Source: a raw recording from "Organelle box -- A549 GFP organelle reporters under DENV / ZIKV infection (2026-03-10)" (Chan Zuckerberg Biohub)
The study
Live A549 human lung adenocarcinoma cells, each well carrying one GFP-tagged organelle marker, were imaged in 3D every 6 h on a spinning-disk confocal in two uninfected wells, a Dengue-virus well and a Zika-virus well. The collection allows organelles and cell shape to be compared across these conditions.

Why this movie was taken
It is one of 32 uninfected control fields with this marker (wells A1 and B1); this one is from well A1. Nobody chose it for what it shows, and it may be uneventful. Left panel: GFP-tagged NPM1, a nucleolus marker, as the archive's maximum projection, which may not span the whole cell depth; it is reduced in size and shown with gamma 0.7 and fixed contrast, and the brightest parts can saturate. Right panel: label-free phase of the same field, one plane, reconstructed from brightfield. 0.353 µm per pixel. Only 4 frames, at 0, 6, 12 and 18 h after the first frame. Cells can move, divide or detach unseen between frames, so following single cells may be unsure. No correction for bleaching, drift or focus was added. Fields of one well may overlap and are not independent replicates.

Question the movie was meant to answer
Without virus, what do the NPM1 signal, the nuclei, and the number, shape and position of the cells look like over 18 h, and does anything change?

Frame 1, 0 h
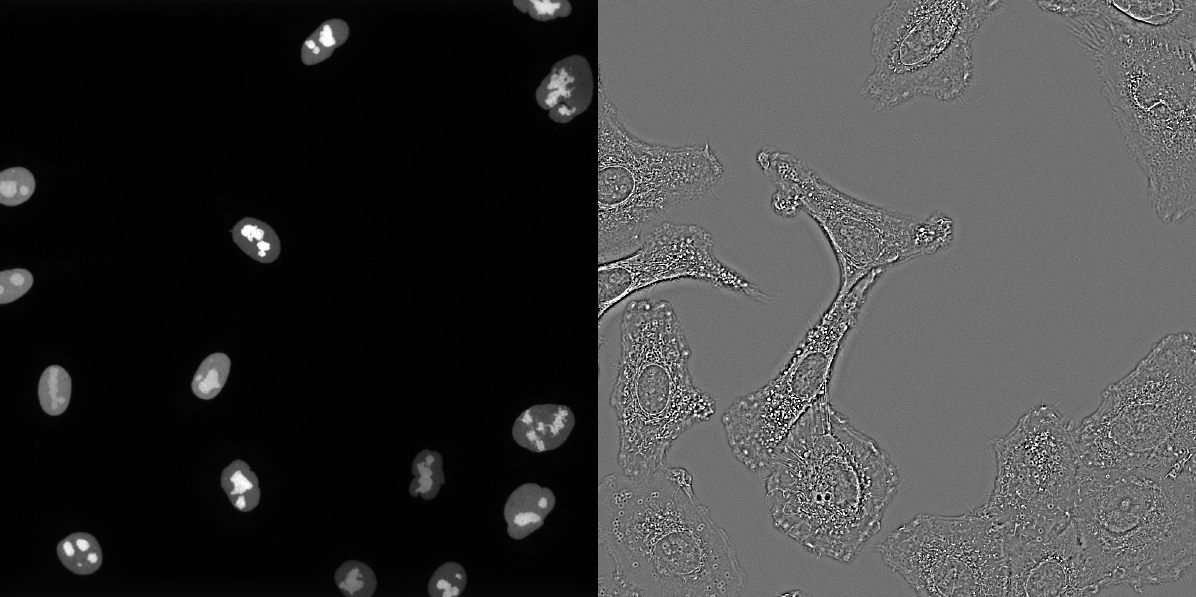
These A549 cells are uninfected, and their GFP-NPM1 reports how each nucleus organises its ribosome factories. From other work, NPM1 is an abundant pentameric protein that binds rRNA and ribosomal proteins and helps the nucleolus's outer granular component condense into a liquid-like compartment. It exchanges constantly with the nucleoplasm. Nucleolar stress can release it, and mitosis disperses it when nucleoli disassemble. The series therefore sets the baseline of division, migration and nucleolar remodelling against which Dengue and Zika wells can be compared.

At the start, all of the roughly 15 nuclei, some cut by the field edge, look interphase: NPM1 is concentrated in nucleoli inside smooth or lobed nuclear outlines, and no cell is rounded for mitosis. One nucleus holds a long NPM1 band resembling a metaphase plate, but its intact outline and flat, spread cell argue for an elongated nucleolus. Nucleoli range from separate round bodies to irregular, branched masses, probably reflecting fusion and differing rRNA synthesis. Nucleolus-to-nucleoplasm contrast also varies, perhaps through tag expression or cell state, although saturation limits comparison of the brightest.

The cells are sparse and adherent. Some touch in small groups, while others stretch out processes or broad lamellae into open substrate, leaving room to migrate and divide.

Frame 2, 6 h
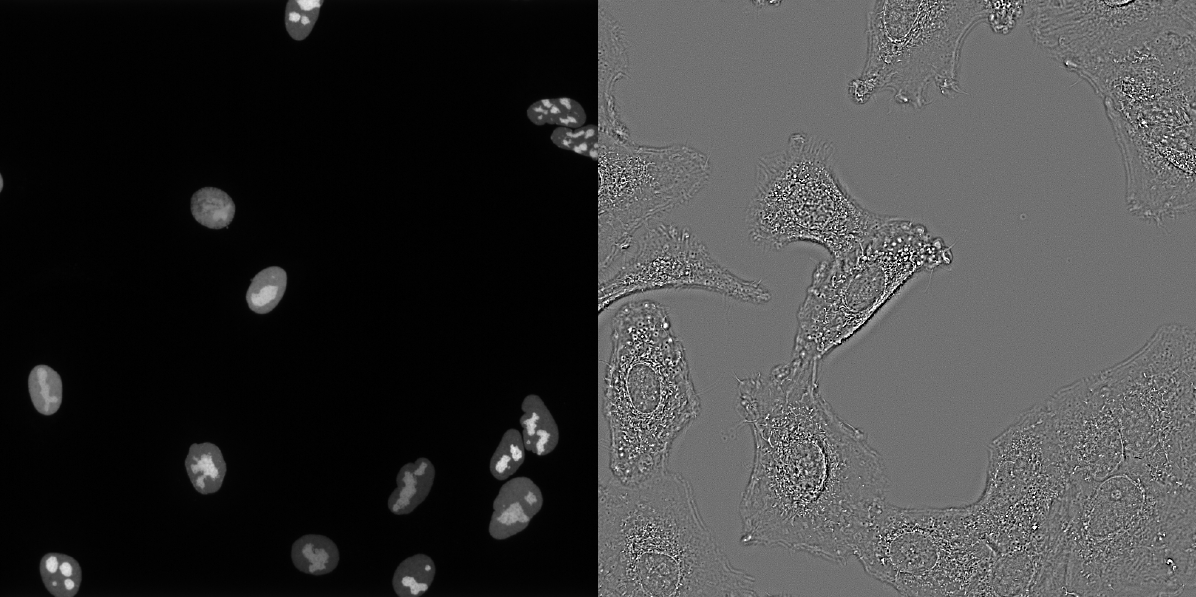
Two cells have probably divided: two right-side nuclei with fragmented nucleoli, the largest in view at 0 h, are each replaced by a close pair of smaller nuclei with several separate NPM1 bodies. This fits nucleoli rebuilding around daughter rDNA clusters, although mitosis itself fell between frames. The count stays near 15 because other nuclei left across the field edge.

In the upper cell of the central pair, NPM1 has largely left its formerly bright nucleoli for the nucleoplasm, now brighter and crossed by dark threads; nucleoli fall from roughly six times the nucleoplasm to about 1.5 times, with one dim remnant. NPM1 is still confined to the nucleus and the cell is still spread, while the phase image shows no clear nuclear rim and a coarser nuclear texture. This is probably prophase: condensing chromatin excludes NPM1 as nucleoli dissolve. Nucleolar stress could also release NPM1, but affecting only one cell makes it less likely.

Its lower partner's nucleus has migrated about 36 µm toward it, while its nucleolar pieces appear to have coalesced with little change in total area. The long NPM1 band elsewhere persists after 6 h, supporting an interphase nucleolus over a metaphase plate.

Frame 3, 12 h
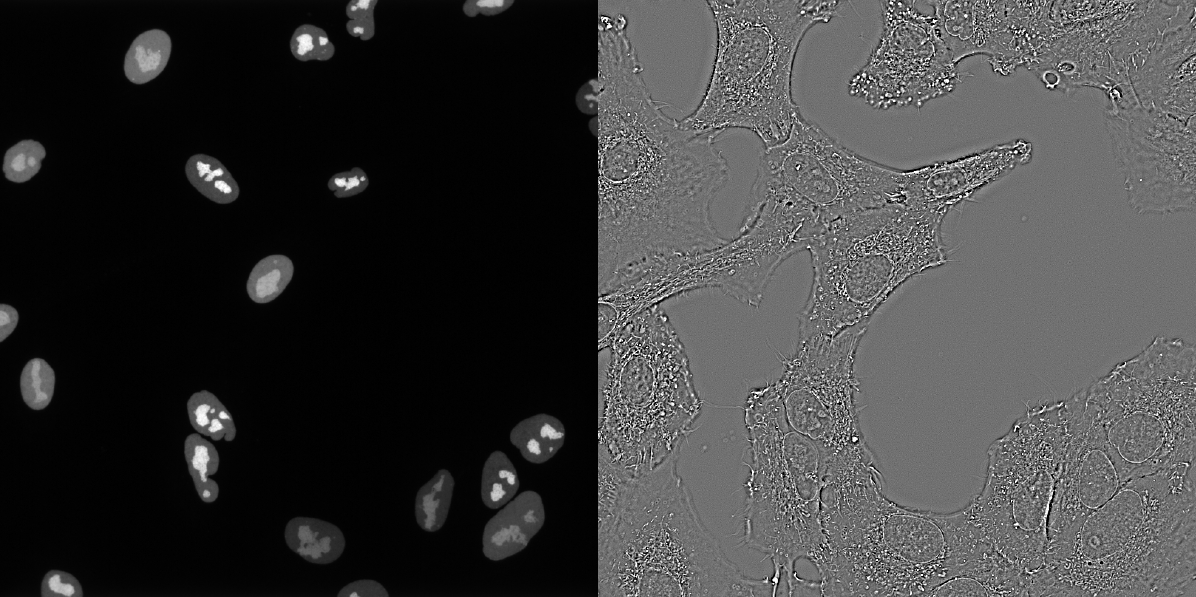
Division has probably continued without virus, and the upper central cell now supports the prophase reading. Its NPM1-dispersed nucleus is gone, and two touching cells lie there, each with bright nucleoli in a dim nucleoplasm. NPM1 has evidently returned to rebuilt nucleoli; from other work, this follows mitotic exit as CDK1 activity falls and rRNA synthesis resumes. The probable daughters' nuclei are already about 48 µm apart. They share a similar, high nucleolar contrast, but one projects about twice the area of the other, whose cell stretches thinly into open substrate, so an incomer cannot be excluded.

Below, one broad cell with a branched nucleolus has been replaced by two narrower neighbours with adjacent nuclei of similar area, probably a second division that fell between frames.

The lower partner, apparently undivided, has enlarged both its nucleus (about 196 to 224 µm²) and its nucleolus (about 44 to 57 µm²) with nearly unchanged contrast, consistent with growth or flattening rather than NPM1 release. The elongated nucleolus persists, so remodelling is not synchronous. Visible nuclei rise from about 15 to 20, through these divisions plus cells entering from the edges, so not all of this is proliferation.

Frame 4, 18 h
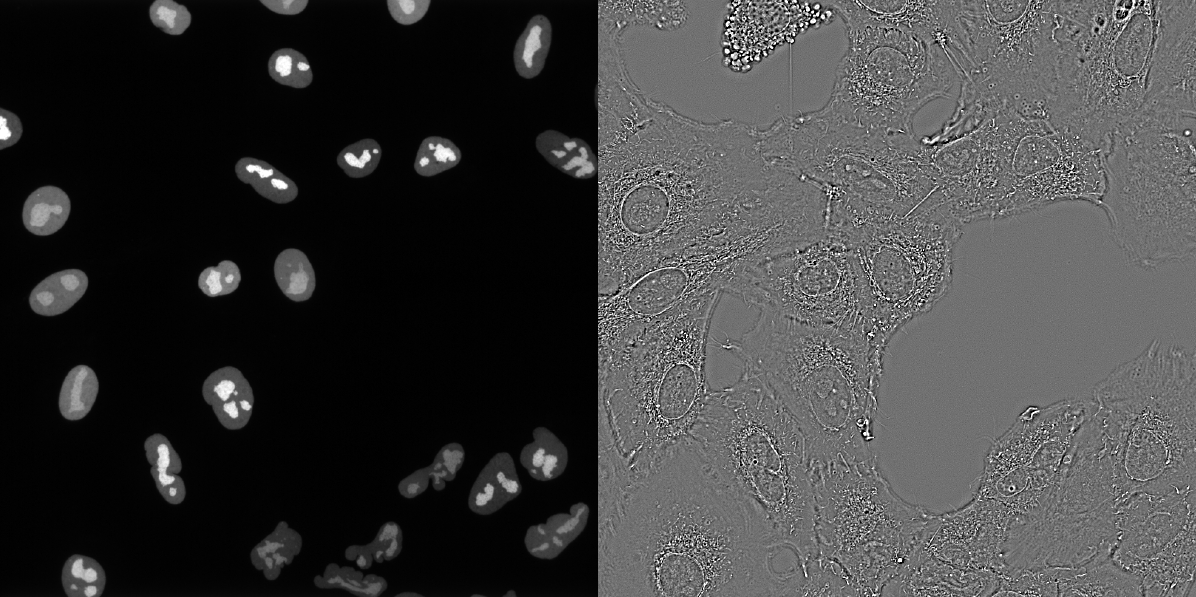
The uninfected cells keep spreading and mixing, while nucleoli are remodelled individually. The two probable daughters below the centre have moved apart, their nuclei now about 34 µm rather than 18 µm apart. The upper nucleus has enlarged by about a third and its NPM1 bodies grow with it, keeping their number and much the same irregular outlines, consistent with G1 growth rather than fusion. The lower nucleus is now pinched into two lobes, with nucleolar NPM1 running through the waist. The long nucleolar band persists through 18 h.

The new feature is nuclear deformation: several weakly labelled nuclei in the lower right group are now lobed or jagged, where similar nuclei were smoother at 12 h. They keep NPM1-rich bodies in flat cells, arguing against ongoing mitosis. Faulty mitotic exit, mechanical strain or imaging stress could explain them.

At the upper edge, one cell is compact and densely granular, but its nucleus keeps nucleolar NPM1, so retraction is a better reading than death. A nearby cell with a similar beaded margin at 12 h now appears flat, its nucleolar pattern unchanged, suggesting that this state can reverse. Nuclei number about 25, but edge entry and uncertain tracking prevent counting divisions.

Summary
In these uninfected A549 cells, GFP-NPM1 follows nucleoli as they assemble around rRNA production, grow and reshape, and, from other work, dissolve and rebuild through each mitosis. At 0 h about 15 interphase nuclei carried NPM1-rich nucleoli, and the cells were sparse, with open substrate between them. By 6 h two right-side nuclei had probably divided, and NPM1 in one central cell had spread into the nucleoplasm, probably in prophase. By 12 h that nucleus had been replaced by two with rebuilt nucleoli, probably its daughters, and a second central cell had probably divided. By 18 h the daughters below the centre had separated from about 18 to 34 µm, one with a nucleus and NPM1 bodies enlarged in step. Nucleoli changed cell by cell, and one long band persisted throughout. Several weakly labelled nuclei at lower right became strongly lobed by 18 h. Spreading, division and edge entry raised the covered substrate from a little over half to over four-fifths, leaving about 25 nuclei in view. No division was caught beyond probable prophase.

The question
The movie answers this partly. Without virus, NPM1 stays concentrated in nucleoli in nearly every cell at all four times, at roughly 1.5 to 6 times the nucleoplasm; the clear exception, at 6 h, fits prophase, with nucleolar NPM1 back at 12 h. Most nuclei remain oval, but lobed ones increase at 18 h. The visible count goes from about 15 at 0 and 6 h to 20 at 12 h and 25 at 18 h; two fields in the other uninfected well also fill up. Cells remain mostly flat and migrate, and contacts increase. One compact, granular cell at 18 h keeps nucleolar NPM1, so death is not shown; in the other uninfected well a similar cell stayed compact for 12 h and had probably spread again by 18 h. Six-hour gaps and edge traffic prevent division or death rates, and one field, partly overlapping its neighbour, cannot define the control range.

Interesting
1. Lobed nuclei cluster at lower right at 18 h, mostly among weakly labelled cells. One weak nucleus was already lobed at 0 h, and other uninfected fields also contain lobed nuclei, some from 0 h, so lobing is not purely a late effect. A fragile subpopulation, mitotic errors, crowding or light damage are possible. In the overlapping field, a lobed cell showed cytoplasmic NPM1 at 6 h only, which might be nuclear rupture or a mitotic event. The shape change is clear, its cause unknown. Image every 10 min with a chromatin marker, lamin staining and a low-light control.

2. Branched or fragmented nucleoli preceded three probable divisions: two between 0 and 6 h, one between 6 and 12 h. The first two were also the largest nuclei at 0 h, fitting late interphase; high rRNA output is another possibility. Confidence is low, since the third was not unusually large and the central prophase cell began with compact nucleoli. Test with a FUCCI cell-cycle reporter and EU labelling of new RNA.

3. Two cells with bright nucleoplasmic NPM1, the long-band cell and the lower central partner, apparently stayed undivided for 18 h, with nucleoli only about 1.5 to 2 times the nucleoplasm. The four probable mothers had shown contrasts of about 3 to 6 before any dispersal. Low-contrast cells might cycle slowly, or overexpressed tag might saturate nucleolar binding. Confidence is low with two cells. Compare tag level, endogenous NPM1, p21 and EdU uptake per cell, and use FRAP to measure exchange.

